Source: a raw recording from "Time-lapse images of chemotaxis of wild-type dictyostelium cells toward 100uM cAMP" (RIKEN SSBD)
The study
Micropipette chemotaxis assays on Dictyostelium discoideum (AX2 background). Gip1 (G protein-interacting protein 1) binds heterotrimeric G proteins. The set holds two recordings: gip1 knockout cells, and knockout cells expressing the N-terminal fragment of Gip1. No wild-type recording is included for comparison.

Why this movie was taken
It is the knockout recording of the set. Cells were starved for 1 h, given cAMP pulses for 4 h and seeded on a glass-bottom dish. The micropipette enters from the right with its tip near the centre; it holds 100 µM cAMP, released at a constant 10 hPa, so the gradient is highest at the tip. It is in place from the first frame; the exact start of release is not recorded (inferred to be about 0 min). One greyscale transmitted-light channel (DIC-like, inferred), no fluorescence; the gradient is not visible. 512 x 512 px, 2.5 µm per pixel (about 1.28 mm across). 333 frames, 30 s apart, 0 to 166 min; every third frame of the source, fixed contrast, no cropping or registration. Background illumination is uneven and drifts.

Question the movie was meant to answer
How do developed cells lacking Gip1 move and become distributed over time around a pipette releasing 100 µM cAMP?

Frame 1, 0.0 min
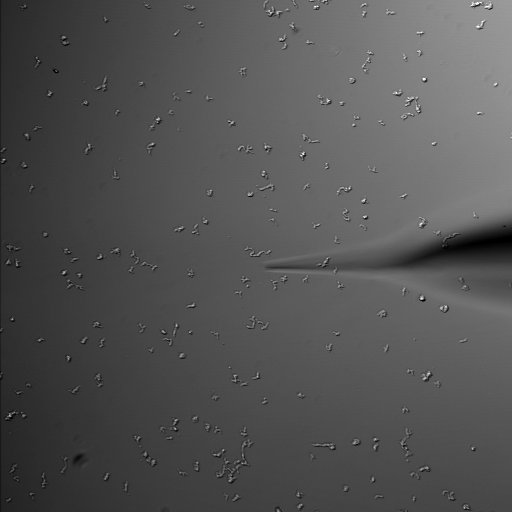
These are starved *Dictyostelium* amoebae, primed by five hours of starvation and cAMP pulses to express the aggregation machinery. In such cells, cAMP binds the receptor cAR1 and activates the heterotrimeric G protein Gα2βγ. Downstream Ras and PI3K signalling then drives actin polymerisation on the up-gradient side, while myosin II contracts the rear. Developed cells can also release cAMP themselves, so neighbours attract one another and line up head to tail in streams.

Gip1 is missing here. In other work, Gip1 holds a pool of G proteins in the cytosol and lets them move to the membrane on stimulation, which extends chemotaxis to high cAMP concentrations. Cells lacking it respond normally to low cAMP but fail above a few micromolar, and with a 100 µM pipette they steer poorly near the tip, whereas cells given Gip1 back reach it (PMC6219514). The pipette, holding 100 µM, therefore tests whether they can steer all the way to a strong source.

At this moment the population is dispersed, with no accumulation at the tip and no common orientation toward it. Many cells are elongated or branched, consistent with polarised, developed amoebae, and some form short chains, probably early head-to-tail contacts. Others remain round and look less polarised. A single frame cannot show whether any cell is moving or already sensing the gradient.

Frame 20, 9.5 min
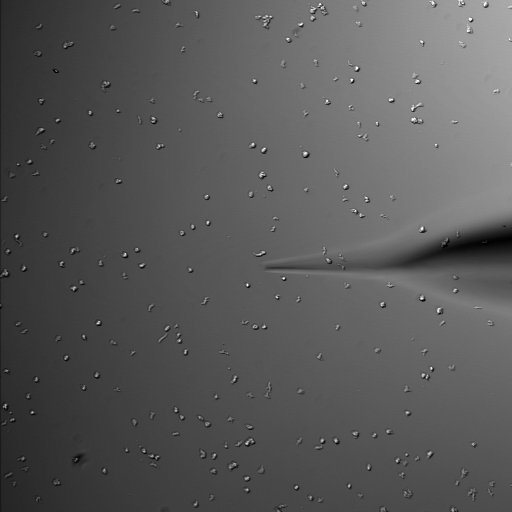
Distant cells first steer toward the pipette and then, like those nearer it, lose polarity and direction. In the first 4.5 minutes amoebae more than about 400 µm from the tip drift inward from all sides at about 2.4 µm/min, while those within 300 µm show no net approach. Many elongated and branched cells meanwhile shorten and round up, and most of the short chains, including the large one far below the tip, break into separate cells; a few groups draw together into compact clumps. Rounding spreads outward: it is marked within about 450 µm by 4–5 minutes and reaches many cells beyond 600 µm only toward 9 minutes. As it does so, the inward drift fades, and no cells gather at the tip.

This sequence fits cAMP spreading from the pipette, guiding cells where it is still low and then probably occupying much of their cAR1 on all sides. In other work, a sudden uniform rise in cAMP makes cells "cringe", contracting through myosin II and losing their leading pseudopod. That usually passes within minutes, whereas many cells here still look round at 9.5 min. High background cAMP would also mask the neighbour-to-neighbour signals that maintain chains. The outward spread makes handling alone a weaker explanation, but without wild-type cells this response cannot be attributed to losing Gip1.

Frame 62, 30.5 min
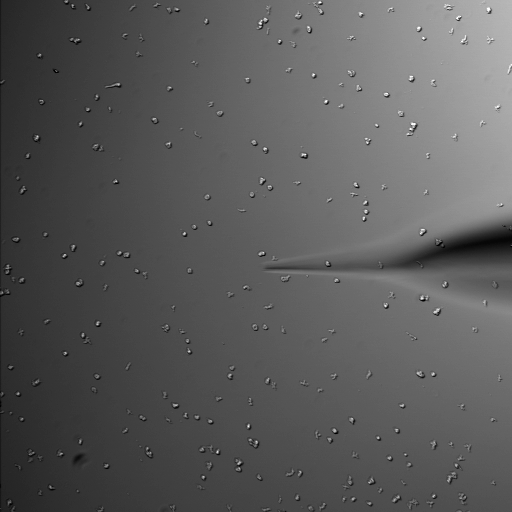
The nearer cells are still wandering locally rather than converging on the pipette, while the outermost ones begin to steer again: 21 minutes on, none have collected at the tip. Two behaviours coexist. Flat, irregular amoebae keep changing outline and shift position, so their actin machinery still makes pseudopods; for the first ten minutes or so they show little shared direction, but after about 20 min those beyond roughly 450 µm edge inward at about 1 µm/min. Compact, round cells mostly stay within about a cell diameter or two of where they were, including several left of and below the tip, and a few small groups rearrange without growing into streams.

Persistent rounding makes a brief cringe an insufficient explanation by itself; poor polarity, weak adhesion or uneven development could contribute. For the motile cells closer in, steering looks impaired. Probably cAMP occupies cAR1 heavily all around each cell, and without Gip1's cytosolic reserve the G-protein response cannot be biased up-gradient, whereas the outer cells sit where it still can be. The gradient is unseen, however, so weak or flattened cAMP delivery remains possible, and there is no wild-type control.

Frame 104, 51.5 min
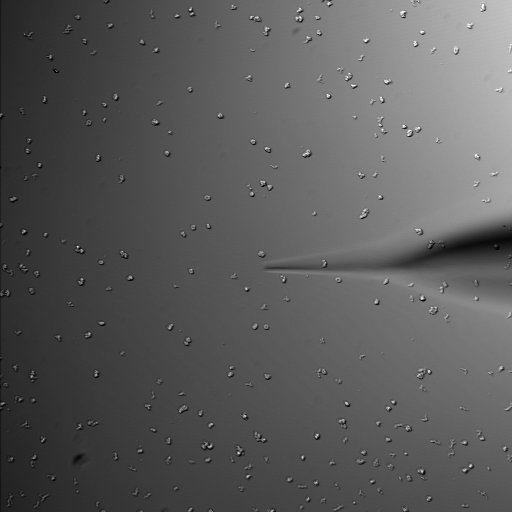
The knockout cells still fail to gather, but how they behave now depends on distance from the pipette. Around the tip, most round cells, including the scattered trios and pairs above, left of and below it, have kept their places to within about a cell diameter for 21 minutes. Such stability suggests they are attached, making weak adhesion a less likely cause of their rounding. Beyond about 400 µm, amoebae keep extending pseudopods and take winding paths, yet on average they gain on the tip at about 1.2 µm/min, from every side; those between roughly 250 and 400 µm make no net approach.

The outer cells therefore read some gradient, though weakly. Probably, cells nearer the source have near-saturated cAR1 and, without Gip1's reserve, cannot sustain a directed front. However, stationary round cells also persist well to the left, so proximity to cAMP is not the whole explanation; uneven development remains possible.

Cell contacts stay local: three cells above the shaft draw into a clump, while another compact group farther up loosens again. Neither develops into a stream, so there is no sign of sustained cAMP relay.

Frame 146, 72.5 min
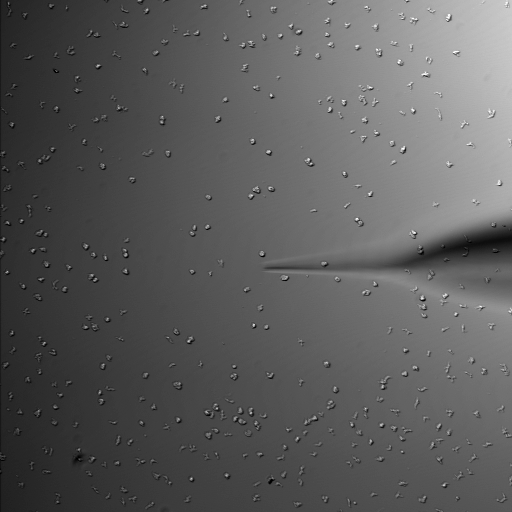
The knockout cells farther out now migrate more decisively toward the pipette, so they can read its cAMP gradient at a distance. Beyond about 400 µm their mean approach rises to about 3 µm/min, from roughly 1 before. Amoebae are clearly more numerous around the periphery than at 51.5 min. Starved cells divide little, so most probably crawled in from beyond the field. Loose groups from opposite sides shift inward: those above and to the right of the tip move down toward it, several by roughly 40–100 µm, while a cluster below moves up. Round cells beside the tip barely move, which argues against stage drift or one-way flow.

The inner zone nevertheless stays sparse. This resembles a front advancing through low cAMP, where cAR1 is partly occupied and G-protein signalling can still be biased. Gip1's reserve would probably matter most closer in, near receptor saturation, but these cells have not yet tested that. The strengthening over time could reflect recovery from the early cAMP rise or continued development; the movie does not separate these. Contacts form only short chains, so individual guidance probably dominates over relay.

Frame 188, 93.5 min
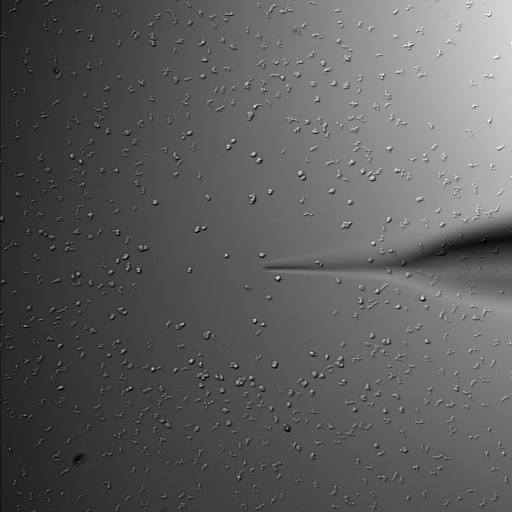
The knockout cells are now converging on the pipette from all sides, which strengthens the case that they can read its gradient at a distance. More amoebae keep entering from the margins, and the crowded belt tightens around a sparse centre. Below the tip its leading cells advance by roughly 80–110 µm in 21 minutes (about 4–5 µm/min), while cells above and to the right also shift inward. The advance is gradual, and the belt stays mostly single cells and short chains rather than streams, so relay still seems minor.

Cell shape differs across the belt. Outer amoebae are mostly thin, branched and full of pseudopods; many at its inner edge are compact and round, and the few beside the tip barely move. Probably rising cAMP occupies cAR1 on all sides there, and without Gip1's reserve the cells lose a dominant front. A roughly 200–300 µm zone around the tip remains nearly empty, but the belt is still moving inward, so this may be incomplete arrival rather than a stopping boundary.

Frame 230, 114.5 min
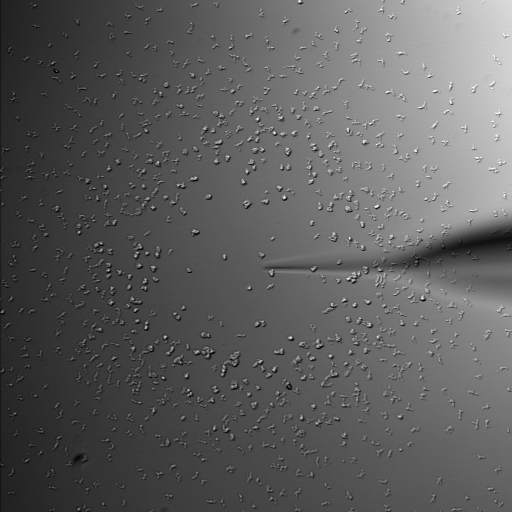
The knockout cells keep migrating up-gradient from afar, but they are piling into a ring instead of reaching the pipette. Above the tip the dense band moves inward by roughly 90–130 µm in 21 minutes, and the outer margins thin as their cells join it. The ring's inner edge advances less: below and to the left of the tip it creeps only about 40–50 µm, slower than the lower edge did before. Arrivals from behind therefore compress the belt, and the core stays nearly empty for roughly 170–270 µm around the tip.

Cells are mostly thin and branched outside the ring and compact at its inner edge, while the few in the core barely move. This strengthens the idea that directed migration fades as cAMP rises, probably because cAR1 nears saturation and, without Gip1's reserve, G-protein signalling cannot stay biased. Crowding seems an unlikely barrier, since open space lies ahead. The edge still creeps, so the stop is not absolute. Local clumps and short chains grow, but no radial streams form.

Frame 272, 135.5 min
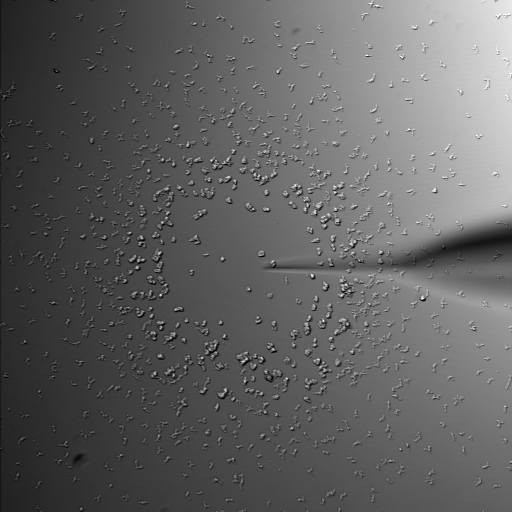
The knockout cells still migrate inward from afar, but they slow sharply as they reach a ring short of the pipette. Amoebae beyond about 400 µm approach at about 8 µm/min, those at 250–400 µm at about 4, and those within 250 µm at only about 1.4, much as in the previous interval. Above the tip the dense band closes in by roughly 70–80 µm in 21 minutes, far more than the few cells leading it. The inner edge to the left and below creeps inward only slightly, so arrivals pack the ring more tightly. Because it is still creeping, incomplete arrival remains possible.

Thin, branched amoebae still feed the ring from outside and become compact as they reach its inner part, and the few cells near the tip make almost no net approach. The core stays sparse to roughly 150–240 µm from the tip. Both crawling speed and directional bias fall with proximity, so more than steering is affected. This fits loss of a biased front where cAMP is high: probably cAR1 nears saturation and, without Gip1's cytosolic reserve, G-protein signalling cannot resolve the remaining difference across the cell.

Ring cells also gather into small clumps and arcs, probably through adhesion and perhaps local cAMP release. That could slow them further, although single cells slow too.

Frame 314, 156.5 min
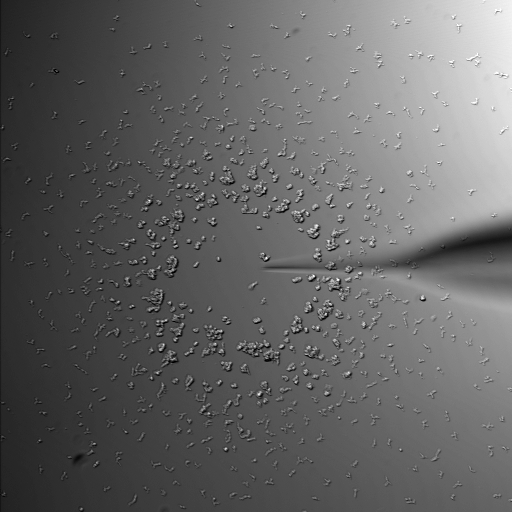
The knockout cells are now consolidating into clumps within the ring while their approach to the pipette stays slow. Below and to the right of the tip, loose arcs of cells draw together into compact, multicellular groups over several minutes, and similar clumps appear around most of the ring. Thin, branched amoebae still feed it from outside, while the margins thin further. The clumped band above and to the right edges inward by roughly 25–60 µm, but the lower and left edges advance only about 20–30 µm, leaving a sparse core about 120–210 µm deep on most sides.

Contacts are clearly persisting, probably through developmental adhesion proteins and perhaps cAMP released by neighbours; about 7.5 h after starvation, such aggregation would be expected. In other work, starving gip1 knockout cells make small aggregates where wild-type cells make streams (PMC8369479), so clumping may partly be a knockout trait. The clumps may act as competing attractants and add to the slowing, so receptor saturation without Gip1's reserve need not be its only cause. Yet two single cells beside the tip merely drew together, and no crowd joined them. A wild-type control would be needed to assign the ring to Gip1 loss.

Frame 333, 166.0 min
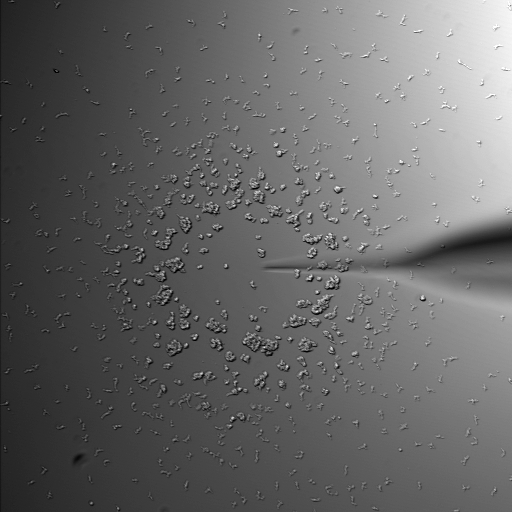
The knockout cells end the recording as a ring of compact clumps around a nearly empty core, still creeping toward the pipette but not reaching it. The arc below the tip tightens into two adjoining clumps, and loose neighbours to the lower left draw into one. Many clumps on opposite sides also move inward by roughly 10–25 µm in 9.5 min (about 1–2.5 µm/min). That opposed motion cannot be drift, and local attraction alone would not readily explain it. The clumps therefore probably keep a weak up-gradient bias.

Inside the core, movement is inconsistent: two single cells approach by about 20–25 µm, while others barely move or shift away. This fits poor steering near receptor saturation without Gip1's reserve, although adhesion, local cAMP and uneven development may contribute. These cells can thus migrate in from afar yet fail to collect at the source over 166 min; without wild type, Gip1's specific share remains unproven.

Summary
Developed *Dictyostelium* cells sense cAMP through cAR1 and heterotrimeric G proteins, which bias actin-driven protrusion up-gradient. In other work, Gip1 supplies a cytosolic G-protein reserve that extends steering to high cAMP, and cells lacking it chemotax poorly near a 100 µM pipette tip (PMC6219514).

Here, knockout cells started dispersed, many of them elongated or branched (0 min). Over the first 4.5 min distant cells moved inward at about 2.4 µm/min; as rounding spread outward from near the pipette and most chains broke (by 9.5 min), that movement faded. Round cells near the pipette then stayed put, while from about 20 min cells beyond roughly 450 µm edged inward at 1–2 µm/min. By 72.5 min many more cells occupied the periphery, most probably having migrated in from outside the field, and by 93.5 min they converged from all sides, outer cells at about 6 µm/min and leading ones at about 4–5. From 114.5 min they packed into a ring, approaching at about 8 µm/min beyond 400 µm but only 1.4 within 250 µm. Between 135.5 and 166 min, ring cells merged into compact clumps that crept inward at roughly 1–2.5 µm/min, and the core stayed nearly empty. Receptor saturation without Gip1's reserve probably explains the slowing, but the gradient was never visible.

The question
Cells lacking Gip1 migrate toward a 100 µM cAMP pipette from a distance but do not collect at its tip within 166 min. They change from a scattered population (0–51.5 min), whose outer members are briefly and then weakly directed, to a converging belt (93.5 min), then to a ring (135.5 min) and a ring of clumps (166 min) whose inner edge lies roughly 105–195 µm from the tip. Thin, branched cells keep feeding the ring from outside, while cells in the core move little and inconsistently.

The movie clearly answers how these cells move and become distributed. It only partly addresses mechanism: without wild-type cells or a measured gradient, it cannot show that Gip1 loss causes the ring. Nor is the ring shown to be a final state, since its inner edge was still creeping inward. The companion recording, of knockout cells expressing only Gip1's N-terminal fragment, shows the same early lull and later convergence that is faster far from the tip than near it, but it is not a rescue control.

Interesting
1. *Early steering, then lasting rounding.* Distant cells moved inward at once, then lost direction as rounding reached them; many stayed round at 30.5 min, longer than a typical cringe. The outward spread points to cAMP arriving from the pipette, although handling stress could add to it. Confidence: high for the sequence, low to moderate for the cause. Test: a buffer-only pipette, and uniform cAMP on wild-type and knockout cells.

2. *Slowing and shape change at the ring's edge.* Branched amoebae become compact there (93.5–135.5 min), and both crawling speed and directional bias fall toward the tip, suggesting a cAMP threshold for losing a dominant front. Confidence: moderate. Test: vary pipette concentration beside a tracer dye while imaging active Ras; a threshold predicts that ring radius scales with concentration. Gip1 re-expression should shrink the ring.

3. *Clumps without radial streams.* Cells adhere and clumps creep inward, yet no radial streams form. In other work, gip1 knockout cells make small aggregates where wild-type cells stream (PMC8369479), so this may be a knockout trait; alternatively, steady cAMP may mask relay while adhesion persists. Clumps may retain collective steering. Confidence: high for the pattern, low for the cause. Test: compare wild type, image a cAMP reporter, block relay (adenylyl cyclase A mutant) or adhesion, and track clumps against single cells.

